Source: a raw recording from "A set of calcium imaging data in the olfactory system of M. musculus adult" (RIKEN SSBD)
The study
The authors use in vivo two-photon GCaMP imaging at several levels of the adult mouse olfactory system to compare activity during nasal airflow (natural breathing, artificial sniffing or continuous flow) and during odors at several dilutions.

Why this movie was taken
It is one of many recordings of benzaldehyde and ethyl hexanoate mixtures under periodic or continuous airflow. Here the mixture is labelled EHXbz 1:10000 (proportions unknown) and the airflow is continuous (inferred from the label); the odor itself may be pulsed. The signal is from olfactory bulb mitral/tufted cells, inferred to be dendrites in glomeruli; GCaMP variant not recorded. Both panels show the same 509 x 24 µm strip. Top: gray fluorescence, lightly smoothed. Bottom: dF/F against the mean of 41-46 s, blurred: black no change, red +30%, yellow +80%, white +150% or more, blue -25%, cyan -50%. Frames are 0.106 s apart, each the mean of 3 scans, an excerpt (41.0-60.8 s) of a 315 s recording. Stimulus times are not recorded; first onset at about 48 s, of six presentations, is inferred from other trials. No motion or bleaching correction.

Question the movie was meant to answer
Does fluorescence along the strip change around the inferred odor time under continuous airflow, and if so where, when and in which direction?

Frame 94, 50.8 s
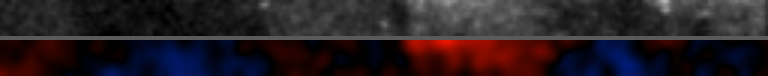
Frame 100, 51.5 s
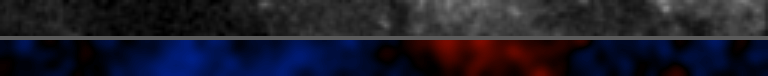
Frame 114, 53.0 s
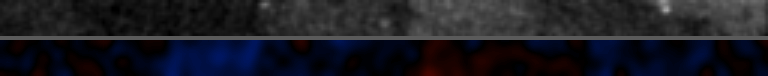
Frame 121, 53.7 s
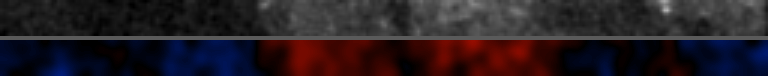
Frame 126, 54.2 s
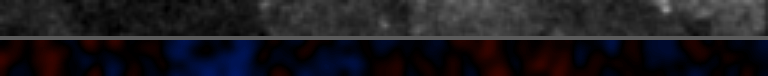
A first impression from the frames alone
A glomerulus with almost no resting fluctuation falls far below rest for about 7 s. Frames: this domain is quiet before the odor (notes give about 1% variation) but sinks 8-10% below baseline by 51.9-52.6 s and recovers smoothly by about 57.6 s, while its neighbours swing around rest. Inference: to fall this far it must carry a steady tonic signal that is invisible as fluctuation at rest. The mid-strip domains show the opposite style, with large swings and no lasting undershoot. Withdrawn tonic glutamate drive, long-lasting inhibition and a calcium extrusion overshoot in strongly loaded dendrites are all possible. The last would need no circuit at all.

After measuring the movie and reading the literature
Odor briefly silences one glomerulus's ongoing activity
In one mouse olfactory-bulb glomerulus, a brief odor is followed by several seconds in which most of its ongoing signal disappears (4 of 4 recordings of one strip) and its response to each artificial sniff almost vanishes (2 of 2), while a strongly excited neighbour keeps its sniff response.

The cause could not be tested: there is no airflow-off movie, no sensory-axon or glutamate recording, no calcium-independent channel and only the first odor presentation. All counts are recordings of one strip, so one glomerulus in presumably one animal.

The reader saw a dim glomerulus sink below rest after an odor under continuous airflow. That is real. In the main movie it holds within 0.5% in 1.5-s averages, falls 8.6% at 51.5-53 s, and recovers with a time constant near 3.5 s. The vessel gap stays flat and the most excited neighbour stays above rest. The dip appears in 4 of 4 movies, with the undershoot profile along the strip correlating 0.93-0.99.

The percentage hides the size. Measured against dark tissue beside it, the glomerulus loses 80, 100, 89 and 99% of its excess brightness. It reaches background within error in 2 of 4, and choosing other neuropil gives 56-105%. A steady calcium signal at rest is therefore well supported.

The periodic-flow movies suggest what that signal is. There the same glomerulus follows each artificial sniff. After the odor its sniff-locked signal falls to 6-8% of normal in 2 of 2, about the fit's no-sniff level, and is back by about 54 s. With neuropil subtracted it is 7-8% in one movie but 22-23% in the other. The surrounding neuropil also loses sniff signal, from haze or a wider effect. I infer that airflow drives the ongoing signal and that this drive is lost for a time.

A cell-intrinsic calcium overshoot fits poorly but is not excluded. The most loaded neighbour shows no undershoot in 4 of 4 and keeps or raises its sniff signal in 2 of 2, possibly through residual odor. The silenced glomerulus loses a similar fraction despite about a two-fold difference in load. Against this, another neighbour, G4, dips more with the mixture that excites it more, in 2 of 2 comparisons.

Averaging three scans barely lowers a 1.7 Hz signal, and equally before and after. Offset changes the percentage, not the fall.

Sensory-neuron adaptation is my first choice: glomerular habituation has been traced to the periphery, and suppressed mitral/tufted calcium usually accompanies reduced glutamate. Inhibition is the main rival. Imaging axons or glutamate here, with airflow on and off, would decide.

The nearest paper opened, PMC13066794, already reports post-odor suppression of odor-excited mitral/tufted glomeruli. What is left as new is the near-total loss of sniff-locked signal in one glomerulus. The probable source, Iwata et al. 2017, could not be read and may plot these traces. I score this as a new case of a known kind.

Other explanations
1. Lateral, glomerular or granule-cell inhibition, or cortical feedback (about 30%). For: G4 is partly suppressed at the same time (sniff ratio 0.65-0.67 and 0.46) while G3 is not; recovery differs with flow pattern. Against: no direct test; would need nearly total inhibition. Not excluded.

2. Intrinsic mitral/tufted silencing, such as a calcium-activated K+ afterhyperpolarization (about 12%). Against: G3 carries the largest load in 4 of 4 movies and shows no undershoot; G1's floor-referenced load is about half as large in periodic (0.13-0.16) as in continuous movies (0.24-0.29) yet the fraction lost is similar (89-99% versus 80-100%). For: in G4 the dip is deeper with the mixture that gives the larger odor response, 2 of 2 airflow pairs. Glomeruli could differ, so not excluded.

3. Calcium-extrusion overshoot, no circuit (about 4%). Against: as above, and it would not readily abolish each sniff transient. For: the G4 load relation.

4. Hemodynamic darkening, focus, bleaching or display effects (about 4%). Against: vessel gap flat, G3 moves up, sniff signal vanishes and returns, 4 of 4 repeats. A small contribution cannot be ruled out without a reference channel.

5. Trace odor in the air line, rather than mechanical force, drives the ongoing signal. Not excluded; it renames the drive and leaves the loss intact.

PROCESSING: Averaging three scans lowers a 1.7 Hz amplitude only to 0.947, equally before and after, so it cannot create the loss. Baseline choice and offset change the percentage, not the gray-level fall. Blur and haze can mix neuropil and G1. The excerpt limits the count to one presentation and cuts off late recovery.

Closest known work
NEAREST OPENED: PMC13066794 (passages read): awake mice, Thy1-GCaMP6f mitral/tufted glomeruli; glomeruli excited during odor are suppressed after it, OFF patterns anticorrelated with ON and long-lasting. Same: excited glomerulus suppressed after odor. Differs: 5-s monomolecular odors, no controlled airflow in the passages read. Left as new: in one glomerulus, the suppression removes nearly all sniff-locked signal (2 of 2 periodic movies).

PMC8059884 (passages read): suppressed mitral/tufted calcium nearly always comes with suppressed glutamate, often below baseline. Same: supports withdrawn drive. Differs: suppression scored from odor onset to 0.5 s after offset.

PMC4585128 (passages read): habituation after 30-s odor attributed to peripheral adaptation. Differs: tests later odor pulses, minutes scale.

PMC7198493 (passages read): OMP-knockout sensory neurons fall silent after repeated odor or mechanical stimulation. Differs: knockout, recordings from sensory neurons.

PMC7378796 (passages read): sniff-locking of sensory and projection neurons. Differs: the passages read do not treat post-odor loss.

PMC6597857 (passages read): suppression visible only when ongoing activity is high enough. Differs: inhalation-linked suppression.

PMC4219419 (passages read): nothing directly matching.

From memory, not opened: Patterson 2013 PNAS (post-odor afterimage); may be closer still.

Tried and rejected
- 'G1 sinks to background in all four movies': narrowed; zero excess within error in 2 of 4, and neuropil placement matters.
- 'Undershoot is unrelated to odor load': narrowed; true between G3 and G1, but in G4 the dip grows with load. The larger percentage dip of periodic movies mostly reflects their higher starting level.
- Neuropil-subtracted sniff loss: weaker in movie 22 (0.22-0.23).
- Display artefact: dip is in both panels and gray is not clipped.
- Drift, bleaching, lateral motion: rejected as the cause.
- G1 as intrinsically quiet: rejected; under periodic flow it is among the most modulated regions.
- Absolute brightness across movies: not compared, because scaling and offset differ.
- Dark neuropil as a separate responder: its fall (about 2.5% continuous, 5-8% periodic) may be haze; not claimed.

